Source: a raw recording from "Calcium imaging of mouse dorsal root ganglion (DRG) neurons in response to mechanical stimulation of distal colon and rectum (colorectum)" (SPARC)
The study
The authors remove mouse colorectum with its spinal nerves and DRGs still attached, keep them in warm Krebs solution (32–34°C), stimulate the colorectum mechanically and then chemically, and image whole ganglia to find which sensory neurons respond and where they lie.

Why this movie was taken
It is one of many recordings made to survey colorectal sensory neurons across T12 to S1 ganglia. This is the L1 ganglion of mouse 20200907 (saline group); the file name indicates graded colorectal distension (steps from 15 to 60 mmHg). "Lyr2" probably means a second focal layer, but this is not stated. VGLUT2 sensory neurons express GCaMP6f (brighter when calcium rises); widefield. Only a small share of a ganglion's neurons serve the colon. Left: fluorescence as deposited, reduced in size. Right: the same field, aligned, showing each spot's rise over its baseline relative to its surroundings (black none, white 6%), lightly smoothed in space and time. It hides field-wide changes; focus shifts, movement or debris can light it up, and rings or crescents are probably dust. 175 frames, one in 7 of 1225 kept, so brief events can be missed. No time stamps, stimulus times or reliable scale; complete recordings last about 30 to 35 s.

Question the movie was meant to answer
Do any neurons in this ganglion change their calcium signal during colorectal distension, and if so which, when and for how long?

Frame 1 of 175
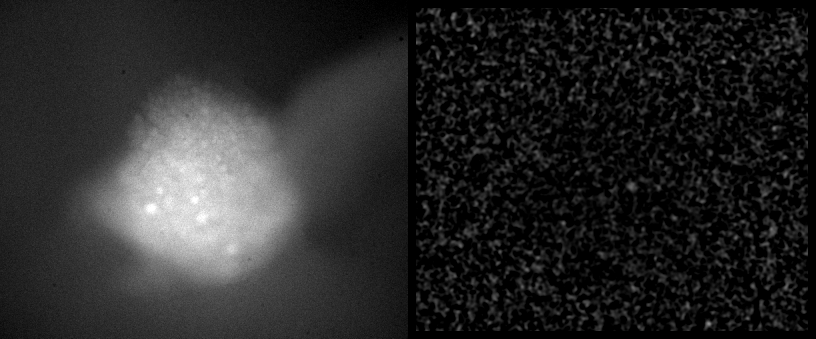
The L1 ganglion holds the cell bodies of sensory neurons whose axons split, one branch running to peripheral targets and the other into the spinal cord. Packed somata give the ganglion its cobbled surface, and a dimmer nerve or root leaves it on one side. A few of these neurons should reach the colorectum, since in mice thoracolumbar ganglia supply it through the splanchnic nerves. When the gut wall stretches, mechanically gated channels in their endings depolarise the axon; spikes that reach the soma open voltage-gated calcium channels, and GCaMP6f brightens. Calcium is then pumped out or stored, so the signal should fall more slowly than the spikes that caused it. Graded distension therefore asks which somata receive colonic input, at what pressure, and whether they keep firing or adapt.

For now the ganglion looks essentially quiet. Five or so somata are already much brighter than their neighbours, but they do not stand out in the map of rise over baseline, so their brightness is standing: strong GCaMP expression, high resting calcium or injury from dissection could each explain it. One faint soma-sized spot within the ganglion sits slightly above the speckle, perhaps a neuron with weak ongoing activity, but one frame cannot separate that from noise.

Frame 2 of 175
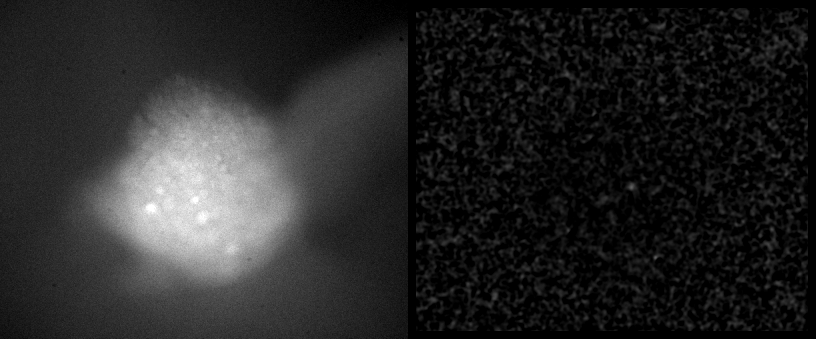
The ganglion as a whole stays at rest, but the faint soma-sized spot near its middle is still there, in the same place and a little clearer now that the surrounding speckle has weakened. Noise should reshuffle from frame to frame, as the other weak flecks have done, so this is more likely to be one neuron with calcium slightly above its baseline. It is not one of the standing bright somata, which again show no rise, so resting brightness and current activity are separate properties here.

The kept frames are probably only about 0.2 s apart, and GCaMP6f signals from a short burst often outlast that, so persistence cannot distinguish ongoing firing from the tail of an earlier burst. Calcium leak in a stressed cell or slight movement also remains possible. Without a stimulus mark, the signal cannot yet be tied to colonic stretch.

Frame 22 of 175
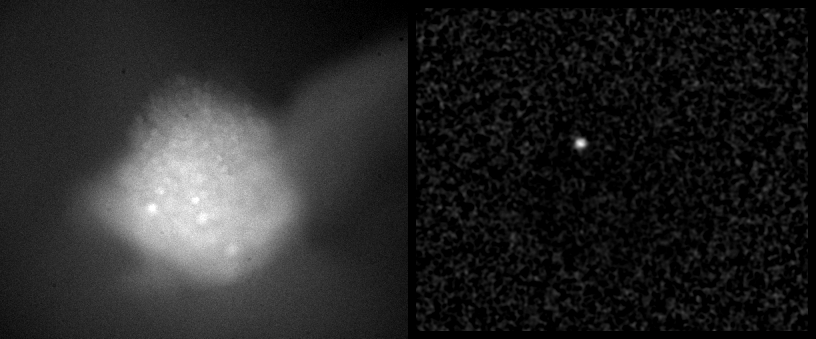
Two L1 neurons have now had calcium rises in sequence, overlapping for a little over a second. The soma near the middle, slightly raised at the start, sags by frame 3, climbs to about 7% above its surroundings by frames 8 to 9, falls to about 2% by frame 12, rebounds at 13 and is back in the background by frame 20. The early sag leaves room for the tail of an earlier burst; the climb and the rebound each need new spikes. A second soma, nearer the ganglion's upper margin, emerges at frame 12, is clear by 15 and is still gaining at 22.

Each main rise takes one to two seconds. In VGLUT2/GCaMP6f ganglia one spike adds upwards of 3% and takes 1 to 2 seconds to clear (PMC6513768), so these rises probably sum a few spikes, although light from out-of-focus tissue dilutes the values here. Staggered, soma-sized signals argue against whole-ganglion movement. A weak, diffuse third spot, clearest from frames 11 to 17, may be a deeper neuron.

Different pressure thresholds or receptive fields along the colon could explain the order, but so could spontaneous firing; without stimulus times, neither neuron can be called colonic.

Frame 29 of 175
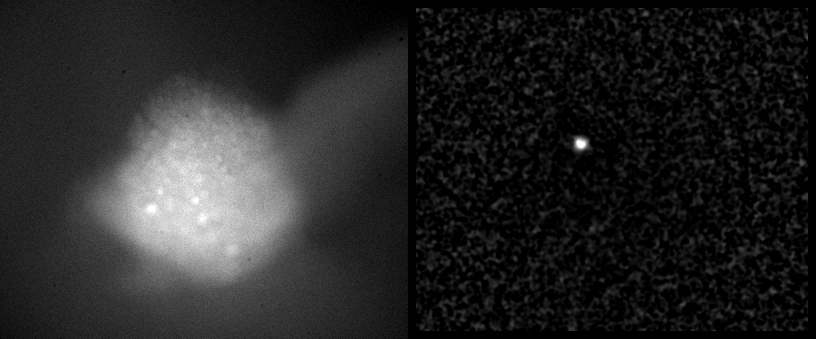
The neuron near the ganglion's upper margin is still loading calcium: its signal holds through frames 22 to 25, then strengthens by frame 27 and stays high to frame 29. It has now been raised for about three seconds. GCaMP6f and calcium clearance alone would give a fading tail, so the late strengthening points to continued spiking, perhaps faster. The map is near white at the soma, but the fluorescence itself shows the rise reaching 9 to 10% over its surroundings, probably several spikes summed.

A weak soma-sized spot lower in the ganglion builds from frame 25, is clearest at 27 and 28 and has begun to fade by 29. At roughly 2 to 3%, it could be one or two spikes in another neuron. It does not lie on either of the earlier active somata, nor on the diffuse third spot.

Sustained firing would suit a slowly adapting stretch-sensitive afferent during held pressure; spontaneous discharge or injury-driven firing would look the same. Most of the ganglion shows no local rise.

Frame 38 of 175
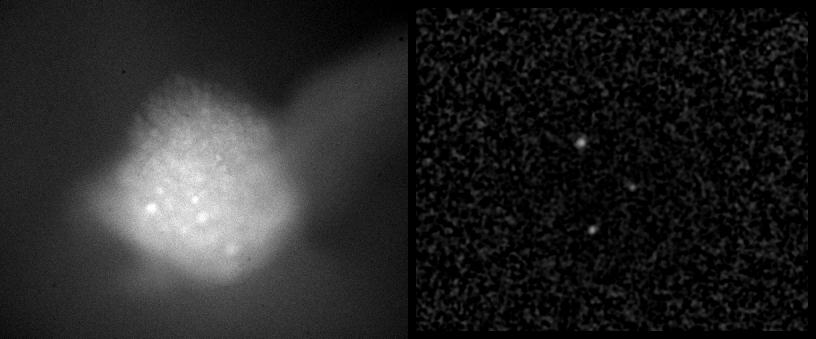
The neuron near the ganglion's upper margin is now losing its calcium signal after four to five seconds of elevation. It stays strong to about frame 35, then drops to well under half by frame 38. A fall that starts late and runs over about half a second fits firing that slowed or stopped while pumps cleared calcium, though the signal has not reached baseline. If pressure was being held, this could be adaptation; if pressure was released, it would be the stimulus ending.

As it fades, other neurons become active. The lower soma that showed a weak spot at frames 27 to 29 rises again by frame 35 and holds to 38, more strongly than before, so that spot was probably a small earlier burst in this same cell. A close neighbour of the upper neuron flashes from about frame 33, peaks at 35 and is nearly gone by 37. The spot that appears toward the nerve at frame 38 lies on the middle neuron of frames 1 to 19, so that cell is starting a second event after more than two seconds of near silence. These scattered, individual onsets suggest separately driven neurons, not coupling or movement, but do not show that the colon drives them.

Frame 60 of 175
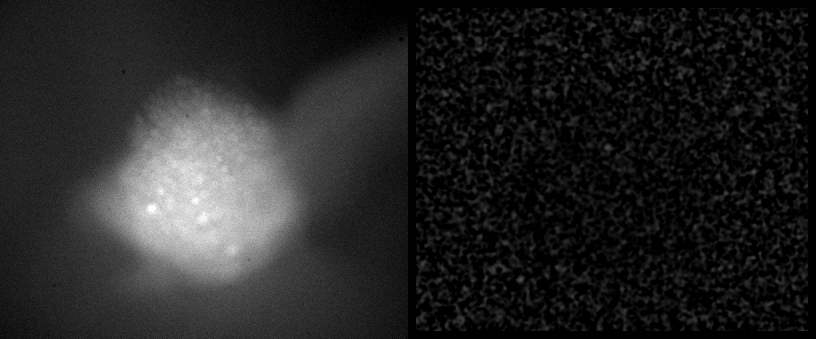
The L1 neurons quieten one at a time rather than together, and by frame 60 only weak activity is left. The lower soma is near background by 42. The upper neuron first rebounds at frame 40, then falls to near background by 44, with only doubtful flickers up to 53. The rebound means new spikes interrupted its clearance, so its main event lasted between five and six seconds.

The middle neuron, which began to rise at frames 37 to 38, stays raised to about frame 55 and is in the background by 58, three to four seconds in all. It peaks near 46, dips at 49 and recovers near 52. That recovery cannot be slow clearance and points to a second group of spikes.

Because the middle neuron peaked while the upper one shut off, a single pressure release cannot easily explain both endings; separate adaptation or spontaneous bursts could. The upper neuron's neighbour, the cell that flashed at 35, gives small events near frames 48, 54 and 58 to 60, each about 2 to 3%. In such ganglia that is roughly what one spike produces (PMC6513768), so this cell is probably firing sparsely and the ganglion is not wholly silent.

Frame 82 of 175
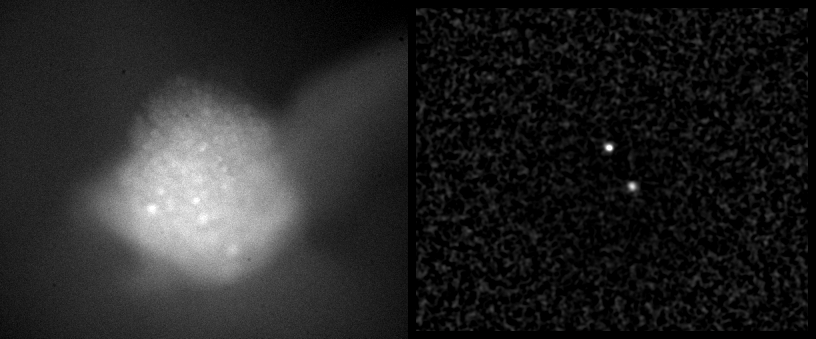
The ganglion's short lull ends as two neurons load calcium one after the other. The neighbour's sparse events end at about frame 61, and no soma is clearly active from 62 to 72, about two seconds. A weak, diffuse spot near the upper margin at frames 68 to 70 may be a deeper neuron. The upper neuron's neighbour then appears at 74, holds at 75 to 78 and climbs near the top of the map by 80, when its soma also brightens in the raw fluorescence. It is the same soma that gave the flash at 35 and the small events of frames 48 to 60, now firing much harder.

The plateau followed by a second climb suggests that firing resumed or accelerated, since one burst should simply decay. The middle neuron, silent at 78, starts its third main event at 79 to 80 and is strong by 82, so its onset took less than about 0.7 s.

That onset falls within a frame or two of the neighbour's second climb. A shared input, such as rising colonic pressure reaching two thresholds, could explain this, but with only two cells and no stimulus mark, chance overlap of spontaneous bursts remains plausible.

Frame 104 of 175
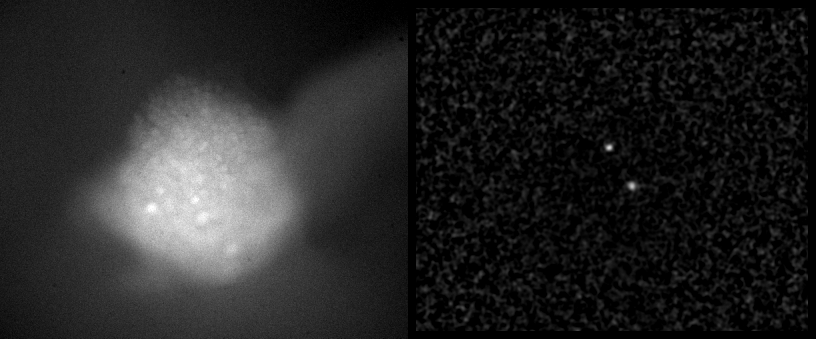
Two L1 neurons, the upper neuron's neighbour and the middle neuron, now switch off and on together, which makes the chance overlap I allowed at frame 82 somewhat less likely. Both are strong at frame 86, have lost much of their signal by 89 and are nearly gone by 93 to 94, a little over a second later. Both start to rise again at 95 to 96. The neighbour then climbs back near the top of the map at 100 while the middle neuron stays moderate, and both ease by 104. Each soma probably cleared its calcium during a pause in firing, then reloaded in a new burst.

The matched timing suggests a common drive, perhaps changing colonic pressure or a contraction of the gut wall. Direct coupling is a weaker candidate, since dye coupling was absent in young adult mouse ganglia and appeared with age (PMC9916822). Their strengths do not scale together, as expected if each has its own sensitivity. A focus shift could also synchronise them, but the standing bright somata show no matching flicker. Without stimulus times, colonic drive is still unproven.

The faint spot lower in the ganglion at frames 91 to 94, and again at 98 to 101, lies on the lower neuron of frames 25 to 41. Each is about 2%, probably a spike or two, and the first comes while the other two cells are pausing.

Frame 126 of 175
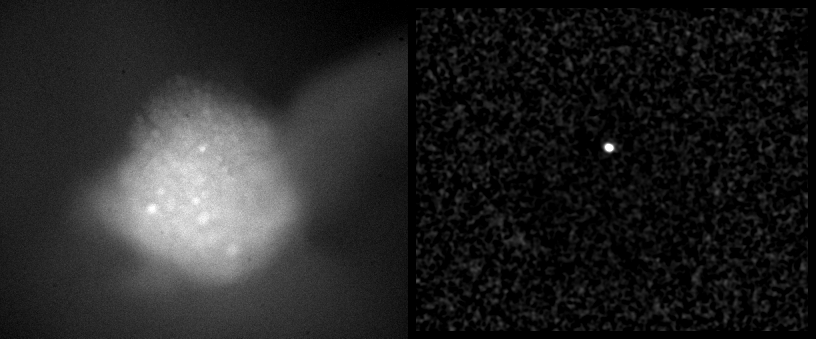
The two L1 neurons dip together once more near frame 105 and both rise at 106 to 107, but then fire on separate schedules, so the common drive I favoured at frame 104 looks weaker. The neighbour of the upper neuron goes back to the top of the map at 108 to 111, while the middle neuron fades almost to background by 111. At 115 to 116 the first has eased and the second is strong again. The middle neuron then weakens by 119 and is essentially gone by 126, just as the neighbour climbs once more and its soma brightens in the raw fluorescence.

Strong coupling would make them rise together, and a single pressure change should not alternate them unless each samples a different stretch of gut or adapts differently. Independent bursting is the simpler reading.

The neighbour has stayed above baseline since 95, probably five to six seconds, and its peaks near frames 101, 110, 118 and 126 come about 1.5 s apart. Decay alone cannot produce these climbs, so spike bursts probably keep adding calcium before it is cleared. The near-regular spacing could reflect the cell's own bursting, or rhythmic contraction pulling on its ending; a slowly adapting colonic afferent or a spontaneously active cell would both fit.

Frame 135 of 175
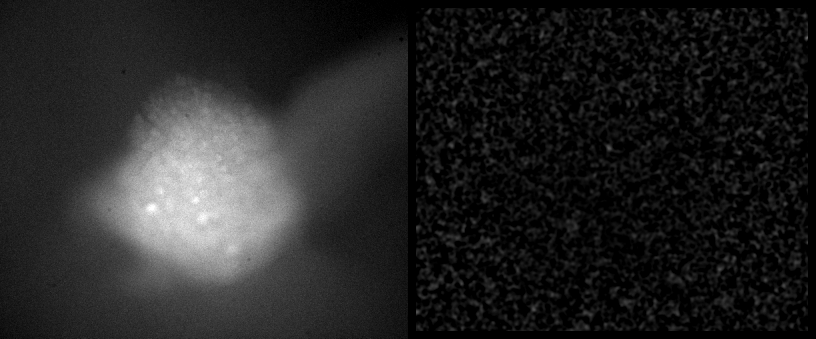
The first L1 neuron has stopped loading calcium and is clearing it, which ends an episode that began by frame 97 and probably lasted about seven seconds. It is still at the top of the map at frames 126 and 127, begins to shrink by 129, then weakens at every step from 131 to 133 and is barely detectable at 135. Its soma sinks back among its neighbours in the raw fluorescence too.

Unlike its earlier stop-and-climb episodes, this fall is smooth and runs over about a second, as expected if spiking ceased and only pumps, stores and GCaMP6f unbinding set the pace. The same cell fell about as fast between frames 86 and 93. Its long plateaus therefore needed repeated spiking, as I had inferred.

A faint spot nearer the middle at 131 fades by 133, perhaps a small burst in another neuron. Adaptation, pressure release or the end of a spontaneous burst could each explain the first cell's silence.

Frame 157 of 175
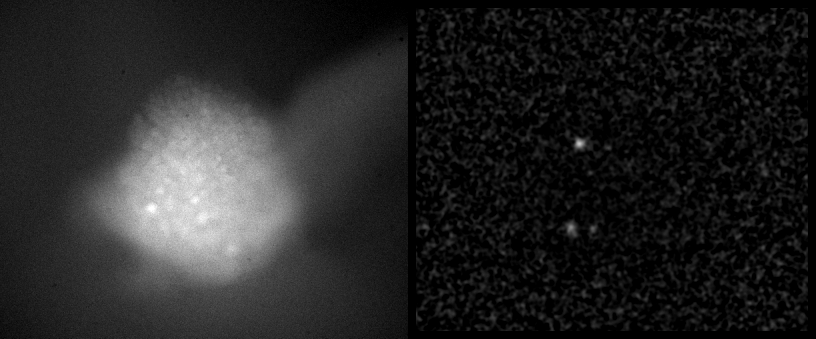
The ganglion goes quiet again, then its neurons come back on in a staggered order. No soma is clearly active from frames 139 to 143, and the upper neuron of frames 12 to 44 is only faintly raised at 144 to 147. By 150, the neighbour that fell silent at 135 is at the top of the map, and the upper neuron is moderately raised. Their main climbs start within about half a second of each other, so they may share an input, but by 157 they diverge: the neighbour is nearly back in the background while the upper neuron strengthens. The middle neuron gives at most a doubtful flicker at 150 to 152. Two lower somata, absent at 153, both rise from 155 and are clear at 157. The smaller is the lower neuron seen earlier; the larger has shown no clear event before, so a fifth neuron has joined.

Different pressure thresholds or receptive fields could spread one distension across several neurons like this, as could independent bursting. The neighbour's event lasts about two seconds and probably reflects a short burst, unlike its earlier sustained episode. The ganglion's sharpness does not change at 157, so a focus shift is a poor explanation for the exchange.

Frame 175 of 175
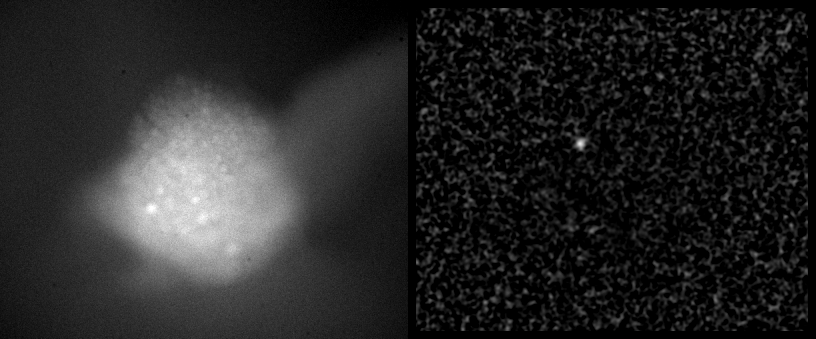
The L1 neurons keep switching on and off individually to the end of the recording. The upper neuron stays strong to frame 160, is faint at 163 and close to background by 166, so it probably stopped firing and cleared its calcium in about a second. It is faintly back at 172 and strong at 175, so a new burst is under way when the recording stops. The lower pair stay raised throughout. The larger soma peaks near 161, dips at 166, recovers at 168 and then declines to roughly a third of its peak by the end. The smaller dips with it at 166, but then climbs to its highest level of this episode near 170 and is still raised at the end. Their shared onset and dip could reflect shared input. Light blurred between neighbours does not explain it, because the two spots stay separate and swap which is stronger. A focus shift explains the exchange poorly, since the standing bright somata do not change in step.

So a handful of neurons change calcium, mostly for one to several seconds and some repeatedly, while most of the ganglion shows no local rise. Repeated bursts could follow pressure steps or gut contractions, but without stimulus times, spontaneous firing remains possible.

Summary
L1 sensory neurons carry peripheral signals to the spinal cord. Spikes reaching a soma open calcium channels, and GCaMP6f brightens until calcium is cleared. Here five neurons were clearly active, usually one to three at a time, while most of the ganglion stayed locally quiet. Times assume about 0.2 s per kept frame. A middle neuron, on the side toward the nerve, peaked near frame 9 (about 2 s) and rebounded at 13; an upper neuron stayed raised from 12 to 43 (2–9 s). A small lower neuron followed near 27 and 37, and the middle neuron returned from 38 to 55. A neighbour of the upper neuron flashed at 35, gave small events up to 60, then, after a lull of about two seconds, became strongly active from 74. The middle neuron returned at 80. Both paused near 94 and resumed together, then diverged; the neighbour stayed raised until about 135 (27 s) and fired again near 150. The upper neuron and two lower neurons were active by 157, and the upper one was rising again at 175. Peak rises were about 4 to 13% over the surroundings. In similar ganglia one spike adds upwards of 3% and clears in 1–2 s (PMC6513768), so the plateaus and renewed climbs need repeated spikes, while the smallest events may be single ones.

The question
Partly. Five neurons clearly change calcium: the middle (frames 1–19, 38–55, 80–92, 95–122), the upper (12–43, 148–163, 172–175), its neighbour (33–36, small events 48–60, 74–90, 95–135, 147–156), the small lower (25–29, 34–41, weakly near 92 and 100, 155–175) and the large lower (155–175). A few weak, diffuse spots may be deeper neurons. Events last from under one second to about eight. What the movie cannot show is that distension caused them: no pressure trace or stimulus times are available. Published work with the same pressure range used 5 s steps (PMC6513768), about 25 to 30 kept frames each, and the staggered onsets here do not form such steps. In a companion recording of this ganglion, also under distension, the large lower neuron fired, most strongly near frame 140, and the upper one only once briefly, while the other three stayed silent. A different focal level or stimulus timing could explain that, but it gives no support for fixed, step-locked responses. Spontaneous or injury-driven firing fits too. Skipped frames and the local map could also hide brief or field-wide responses, so the count is a minimum.

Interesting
The same somata return after long silences: the upper neuron at frames 29 and 175, the middle one at 9, 46 and 85. This could mean repeated stimulation, gut contractions or intrinsic bursting. I am fairly sure of the recurrence, not the cause. Record without distension, with pressure logged, then cut the nerve to the gut.

The upper neuron's neighbour and the middle neuron switched off and on together (frames 86–97), then alternated (108–126). Over the whole movie their correlation is weak (about 0.3) and, with ten possible pairs, could be chance; I have low confidence in any link. Repeat identical distensions at full frame rate, test correlation against shuffled events, and map receptive fields by local probing. The neighbour's peaks near 101, 110, 118 and 126, about 1.5 s apart, would be worth comparing with a record of gut contractions.

The standing bright somata showed no clear rise here, while active neurons were not especially bright at rest. The bright cells could be damaged, calcium-loaded or simply strong expressors. I am confident of the pattern in this movie, unsure of the reason: in the companion recording the brightest soma did rise in the map, partly while the ganglion's edge also lit up, so either movement or a real response is possible. High potassium at the end would test whether they can respond, a dead-cell dye would test damage, and a retrograde colonic tracer would show which cells serve the gut.

